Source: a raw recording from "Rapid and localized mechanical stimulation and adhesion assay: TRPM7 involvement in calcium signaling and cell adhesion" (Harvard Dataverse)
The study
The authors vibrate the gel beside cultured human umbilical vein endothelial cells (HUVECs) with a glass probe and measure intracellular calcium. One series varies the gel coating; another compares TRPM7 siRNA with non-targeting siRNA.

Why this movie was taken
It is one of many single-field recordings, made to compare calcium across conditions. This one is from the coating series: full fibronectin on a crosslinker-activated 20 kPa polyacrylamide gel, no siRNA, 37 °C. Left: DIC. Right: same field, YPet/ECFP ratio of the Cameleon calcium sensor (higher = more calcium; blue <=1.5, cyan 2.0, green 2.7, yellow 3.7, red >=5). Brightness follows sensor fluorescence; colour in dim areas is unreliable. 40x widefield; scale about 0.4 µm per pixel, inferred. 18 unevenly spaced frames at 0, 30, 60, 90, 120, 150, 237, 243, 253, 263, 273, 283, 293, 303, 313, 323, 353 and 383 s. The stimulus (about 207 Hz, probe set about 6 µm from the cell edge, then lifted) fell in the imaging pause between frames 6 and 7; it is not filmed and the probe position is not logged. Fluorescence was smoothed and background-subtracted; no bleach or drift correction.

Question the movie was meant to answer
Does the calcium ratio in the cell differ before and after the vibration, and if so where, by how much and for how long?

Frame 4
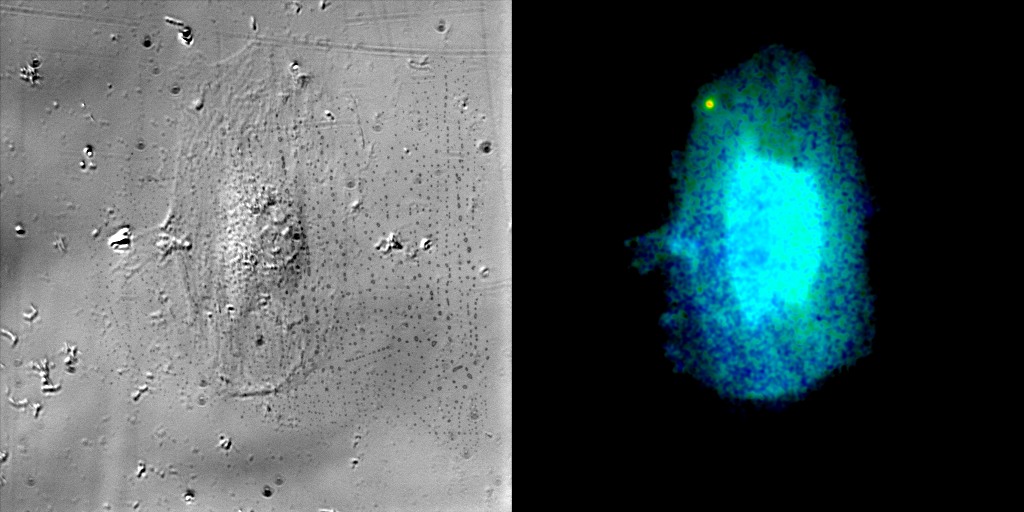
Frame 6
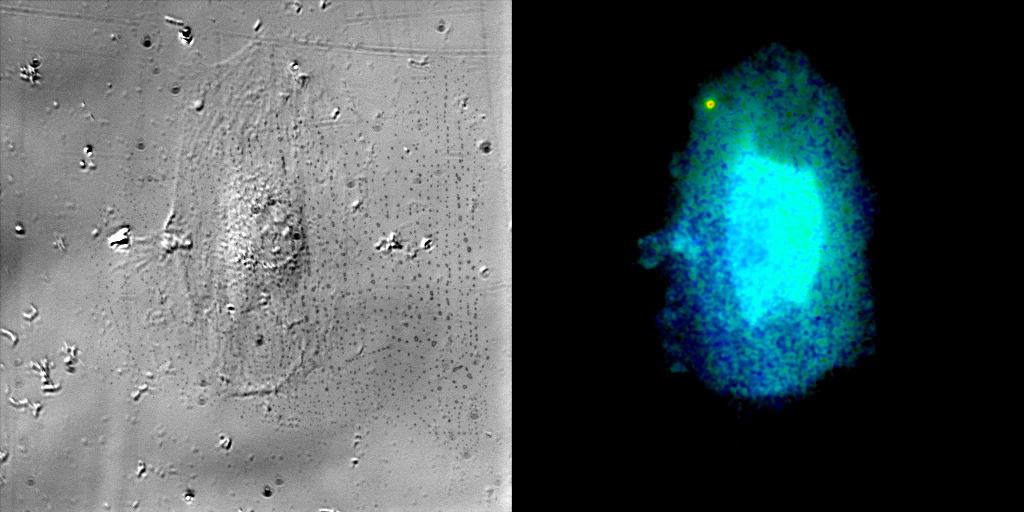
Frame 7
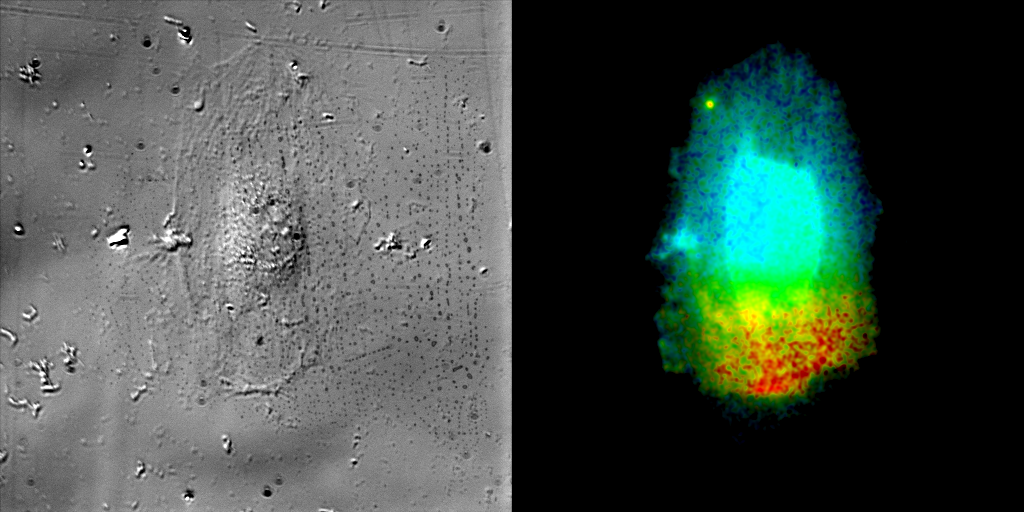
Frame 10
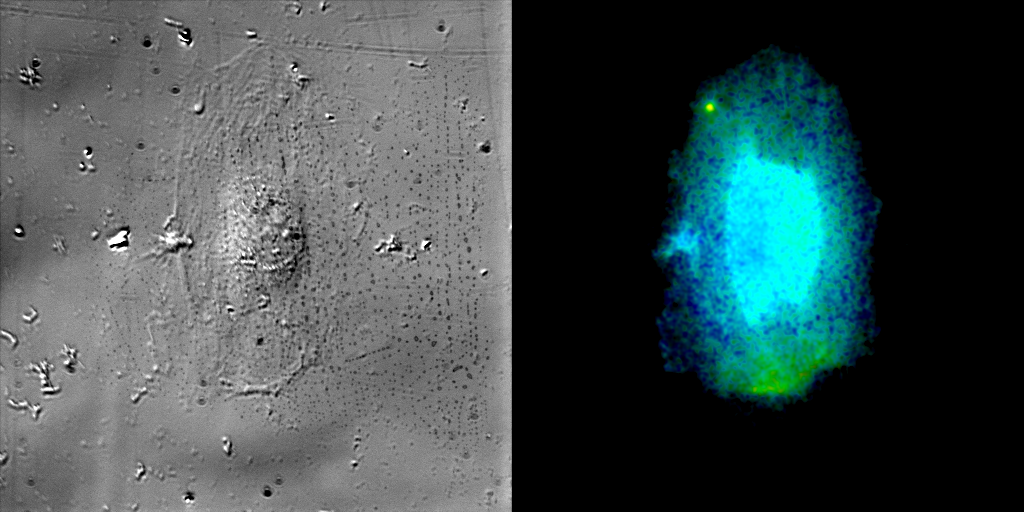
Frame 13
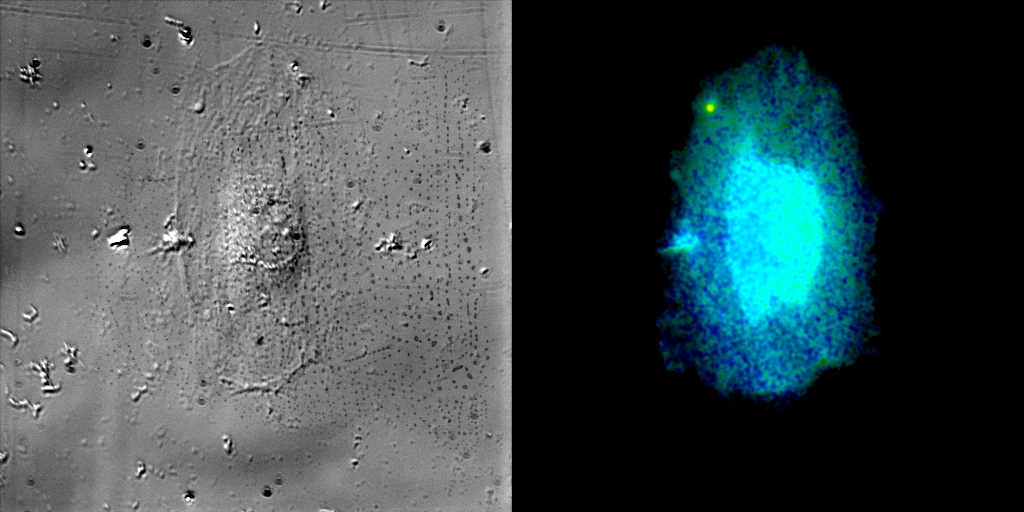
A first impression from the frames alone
A nearly stationary calcium front that holds for about 6 s, then collapses. Seen: in frames 7 and 8 (237 and 243 s on the schedule) the raised zone ends at almost the same line across the thick centre, and the pole loses only a little ratio. By frame 9 (253 s) most of the rise is gone, and the nuclear part never follows. Established: free spread from a pole this large should push the border inward unless buffering and pumping hold it, and first-order clearance from a stopped source should fall fastest at first. Inference: a source may have stayed active until about 243 s and then shut off, with uptake near the organelle-rich centre acting as a barrier. That would mean entry or release outlasted probe contact, rather than being a passive after-image of the vibration. Three frames cannot fix the kinetics, and the sensor may be near saturation at the margin, which would hide an early fall.

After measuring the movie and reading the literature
Calcium cap holds six seconds, then drains
In one blood-vessel cell filmed just after a brief vibration beside it, the calcium rise at one end barely shrank for six seconds and then drained several times faster, which suggests, but does not prove, that calcium kept being supplied for some seconds after the probe was lifted.

First, the limits. The tests that would decide the cause (calcium-free medium after probe lift, pump block, calibrated or faster imaging) cannot be run on these data, and the plateau in this cell is one pair of frames. Two checks weaken the reading: if the sensor's ceiling is barely above 5, the rise in absolute loss nearly disappears, and a slow sensor with no lasting source fits about as well if its delay is 9-12 s.

What is seen is solid. At 237 s the lower pole carried a more than two-fold rise at its margin, fading inward over tens of micrometres. Six seconds later the foot of this gradient was within 5 px of the same place in four strips; ten seconds after that it had withdrawn 44-83 px. The upper part of the gradient was already retreating by up to 13 px. Cell-wide excess went 0.341, 0.301, 0.102, 0.034. Drift, clipping and duplicated frames do not explain it, and a timing error would have to shrink 6 s to about 1.2 s.

The first reading needs three corrections. The border is a slope, not a wall. The nuclear zone rises by 4-12%. The margin fades gradually and keeps a remnant until 283 s.

The cause is inferred. Spreading does not change content, so memoryless pumping after the source stops should remove most at the start; here loss sped up as content fell. That survives conversion to calcium for ceilings of 5.5 and above. Models with a source fading over 10-13 s fit better than saturable or delayed pumping at realistic diffusion. The long sensor delay is hard to reconcile with local falls of 0.20-0.28 per second in two other cells. I put a source outlasting resumption at about 55%. A sharp switch-off at 243 s is not established and a barrier is not needed.

Counts limit the claim. Of five other vibrated cells, a still border appeared in one, advanced in three and retreated in one. Loss sped up in three of four readable ones; the fourth lost calcium fastest at the start.

The source paper reports the local transient and its peak; I found no border or decay analysis in the passages read. The group's earlier study shows that entry triggers such responses and stores spread them. The nearest kinetic parallel is laser wounding, where calcium rises until the hole closes after about 6 s and the front stops. What is left as new is one endothelial cell showing a similar hold after gentle vibration, source unidentified.

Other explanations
1. Sensor delay, source ending near resumption: about 20%. Fits well only at about 9-12 s, longer than the observed falls allow for a first-order sensor. A shorter delay probably contributes. Against it alone: NORMAL 04-20 C4, same sensor, shows no plateau, although its source could have stopped earlier.
2. Delayed speeding-up of pumps, no source: about 15%. Fits frame 8; worse overall than the fading source in every setting tried. Needs drugs to exclude.
3. Sensor near saturation hiding an early fall: about 5-10% as whole cause. The true ceiling is unknown; other cells clip the scale at 5. At 5.2 the absolute test fails, though the fractional loss rate still rises from 0.060 to 0.142 per s.
4. Saturable pumping with almost no spread: under 5%. Competitive only at about 1 µm²/s, below the 27 µm²/s estimated in PMC7895973.
5. Organelle uptake barrier: not required and not tested. The profile is smooth and fronts in two other cells cross the thick centre.
6. Drift, duplicates, clipping, timing: not the main cause.
7. Nature of the source (stretch channels, store release, or a small membrane wound): not separable here.

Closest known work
Nearest: PMC7895973 (passages opened). Laser wounds in MCF7 cells with GCaMP6s: calcium rises until the hole closes (mean 5.45 or 6.81 s); in the model the front then stops expanding and calcium decays; D about 27 µm²/s. Same: a local source lasting seconds, then a front that stops and content that falls. Different: a known hole, a different cell and constant-rate pumping. Left as new: a hold-then-inward-to-outward withdrawal after a brief non-contact vibration in an endothelial cell, in 1 cell, cause untested.
PMC3203865 (opened): same group's earlier study, HUVEC on gels vibrated at about 140 Hz; 80% global, 20% local responses; EGTA abolishes most, thapsigargin or U73122 leave mainly local ones. No border or source duration in the passages read.
PMC4422584 (opened): source paper; local transient, peak only.
PMC13679644 (passages opened): sustained sources can give expanding, not stationary, profiles, so a still border alone does not prove a source.
PMC10161044 (passages opened): HUVEC laser wounds reseal within 30 s with a calcium wave.
PMC6692577 and PMC4337650: abstracts only; localised endothelial TRPV4 signals recruiting store release, and force-induced entry and release in stem cells.

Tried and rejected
- Sharp stationary wall: rejected; graded profile.
- "Nuclear part never follows": corrected; 4-12% rise.
- Abrupt collapse at the pole: corrected; rate about doubles and a remnant lasts to 283 s.
- Border still as a general feature: rejected; 2 of 6 cells, and the same measurement detects advances of 45 and 111 px in two others.
- First reaction-diffusion fit let diffusion run to near zero and converged poorly; replaced by fixed-diffusion fits. A check stopped before all settings printed.
- Step-off source: not preferred over a fading source in most linear-clearance fits.
- Sensor delay: first dismissed by hand, then fitted. It fits well if 9-12 s, so it stays a live rival, limited by the fast falls in a check.
- Source-free memoryless clearance: disfavoured unless the ceiling is near 5.

